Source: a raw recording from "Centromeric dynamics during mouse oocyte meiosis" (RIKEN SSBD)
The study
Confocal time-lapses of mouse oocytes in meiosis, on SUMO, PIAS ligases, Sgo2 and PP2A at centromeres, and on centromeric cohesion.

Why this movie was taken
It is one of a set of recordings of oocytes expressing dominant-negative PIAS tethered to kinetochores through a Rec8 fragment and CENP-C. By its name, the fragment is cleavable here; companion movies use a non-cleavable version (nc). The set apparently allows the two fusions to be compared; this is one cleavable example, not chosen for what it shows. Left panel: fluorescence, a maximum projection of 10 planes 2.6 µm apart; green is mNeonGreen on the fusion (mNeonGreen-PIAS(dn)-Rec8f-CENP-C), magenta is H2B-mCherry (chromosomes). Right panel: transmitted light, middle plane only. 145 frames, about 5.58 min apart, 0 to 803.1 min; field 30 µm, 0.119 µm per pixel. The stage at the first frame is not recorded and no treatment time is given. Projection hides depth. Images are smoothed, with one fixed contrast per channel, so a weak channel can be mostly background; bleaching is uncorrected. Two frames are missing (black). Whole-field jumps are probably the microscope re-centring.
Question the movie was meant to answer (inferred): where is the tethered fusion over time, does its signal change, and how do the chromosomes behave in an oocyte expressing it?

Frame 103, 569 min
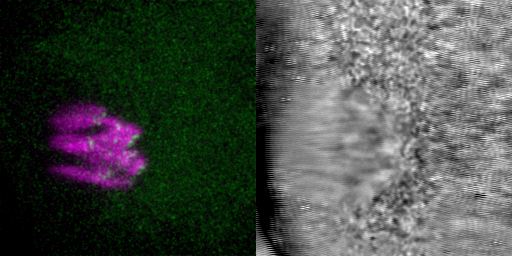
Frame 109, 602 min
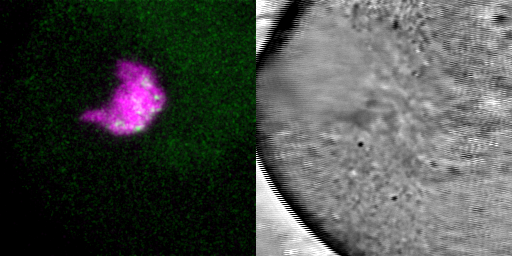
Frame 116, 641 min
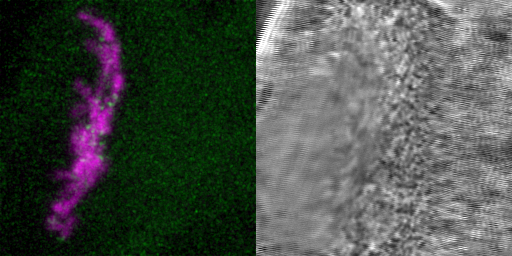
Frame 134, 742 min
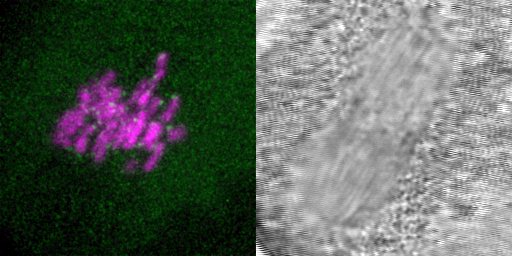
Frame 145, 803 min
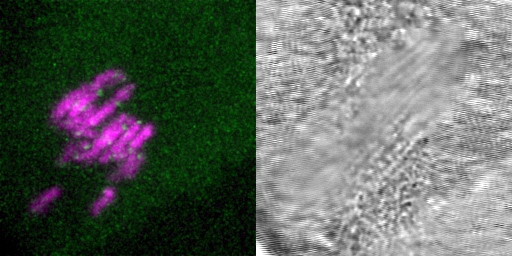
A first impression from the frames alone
Meiosis II chromosomes keep leaving and rejoining the equator of an intact bipolar spindle. Frames: after regrouping at about 669-675 min, rods lie toward both poles at 686 and 708 min, mostly regroup by 731-742 min, scatter again at 753-781 min and partly return by 803 min. Two rods are still outlying then. The streaked spindle stays bipolar and no two sets part, so this is not anaphase II or spindle collapse. Knowledge: congression normally finishes earlier (about 2.5 h after anaphase I, per the notes), and freed single chromatids are known to scatter and return. Inference: early loss of centromeric cohesion under tethered PIAS(dn), or intact sister pairs with poorly corrected attachments. The H2B signal of detached bodies (about 40% of a bivalent, per the notes) does not separate these. Companion movies scatter or hold a plate without following linker type.

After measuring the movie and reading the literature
Egg chromosomes stray from and rejoin their equator
In a mouse egg in the second meiotic division, several small chromosome bodies, probably sister chromatids that came apart too early, repeatedly lie out toward both ends of an intact spindle and then thin out again, a behaviour already published for loose chromatids in eggs.

After its first division this mouse oocyte builds a bipolar meiosis II spindle, but its chromosomes do not stay at the equator. Separate bodies number 0 at frame 121, 3 at 124, 0 at 125, 3 at 127-128, 0 at 133, 6 at 138 and 2 at 145. From frame 121, 22 of 25 frames have at least one and 10 of 25 have bodies on both sides; the result holds over five thresholds. The spindle stays streaked and bipolar in the frames viewed, and no two sets part. The return of any single rod is not shown: tracks last at most 6 frames. Projection can hide bodies and shift counts, but cannot create rods across dark gaps.

The behaviour repeats clearly in 2 of 5 other movies: cleavable L51 (both sides in 44/62 frames) and non-cleavable L14 (22/57). Non-cleavable L13 is weak (4/46), cleavable L47 holds a plate (0/34), and L45 left the field. Straying therefore does not simply follow linker type. L51 still strays about 7.7 h after anaphase I, too late for ordinary congression.

What are the bodies? Isolated strays hold 0.67 of a nominal sister pair here (27 bodies), 0.71 in L51, 0.51 in L14 and 0.58 in L13. In the main movie 0 of 105 isolated meiosis I bodies fall below 0.7, though 4-8% do in the others. Of 33 main strays 32 show no more than one centromere spot, against 8 of 13 L47 bodies. This favours single chromatids, at about 70%. Against it, 0.67 is above the expected 0.5, 17 of 33 strays show no spot at all, sister spots can merge, and L51 may hold a mixture. Intact pairs with unstable attachments remain the main rival. Spreads with centromere staining are needed and absent.

The cause is untested. No oocyte lacks the fusion, and light or injection damage could contribute. A cleavable linker should release PIAS(dn) at anaphase I, yet two cleavable oocytes stray most; release itself was not shown.

The source is almost certainly Ding et al. 2018, which could not be opened; it is cited for PIAS and SUMO maintaining pericentromeric cohesion after anaphase I. The behaviour is published: after partial Rec8 removal, freed chromatids in metaphase II eggs disperse and about 62% realign within 3 h (PMC9858517), and tunable REC8 degradation gives similar scattering (PMC12618256). Only the setting is new, so interest is low.

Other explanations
1. Intact sister pairs with unstable attachments (about 20%). For: 0.67 exceeds 0.5, and some L51 bodies are near a full pair. Against: low H2B and few double spots. Aurora-B SUMO-site mutants misalign meiosis I chromosomes (PMC11496499). 
2. Unfinished ordinary congression (about 5%). For: the main movie ends about 4.3 h after anaphase I. Against: L51 still strays about 7.7 h after, while L47 settles by about 3.6 h. 
3. Light, injection or culture damage causing cohesion loss unrelated to PIAS(dn): compatible with chromatids, cannot be excluded without controls. 
4. Anaphase II, spindle collapse or activation (under 3%). Against: no two-way parting, bipolar spindle. 
5. Projection, re-centring or segmentation artefact for the presence of strays (under 2%). Against: stable over five thresholds, dark gaps in images. Projection does affect the exact counts and the intensity ratio.

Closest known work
Nearest: PMC9858517 (opened): single chromatids made by partial Rec8 removal in metaphase II mouse eggs disperse, and about 62% of misaligned ones realign within 3 h; without F-actin some cycle between opposite sides. Same: dispersal and regrouping. Differs: Rec8 was degraded in meiosis II arrest and chromatids were tracked in 3D; here a PIAS(dn) fusion is present from meiosis I and bodies are neither tracked nor proven chromatids. What is left as new is only the setting (one more perturbation), without proof that it is the cause. 
PMC12618256 (opened): tunable REC8 degradation gives up to four single chromatids in 1.5 h, with scattering volumes. 
PMC12436617 (opened): uncontrolled separase gives single sisters; cites Ding 2018. 
PMC11496499 (opened): Aurora-B SUMO-site mutants misalign meiosis I chromosomes; different stage. 
PMC3149067 (not opened, abstract opening): extended mitotic metaphase scatters chromatids. 
PMC9194678 (opened): SUMO in mouse oocytes; not relevant to straying.

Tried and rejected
Absolute intensity against a meiosis I bivalent: rejected because meiosis II total H2B rises with time; replaced by total/20 in the same frame. Fibre axis from transmitted light: weak coherence in the main movie, kept only as support. Counting all rods to test for more than 20: the mass does not resolve. Linking single rods over time: tracks too short to prove a return. Loss of green as a test of cleavage: no clear difference by linker.

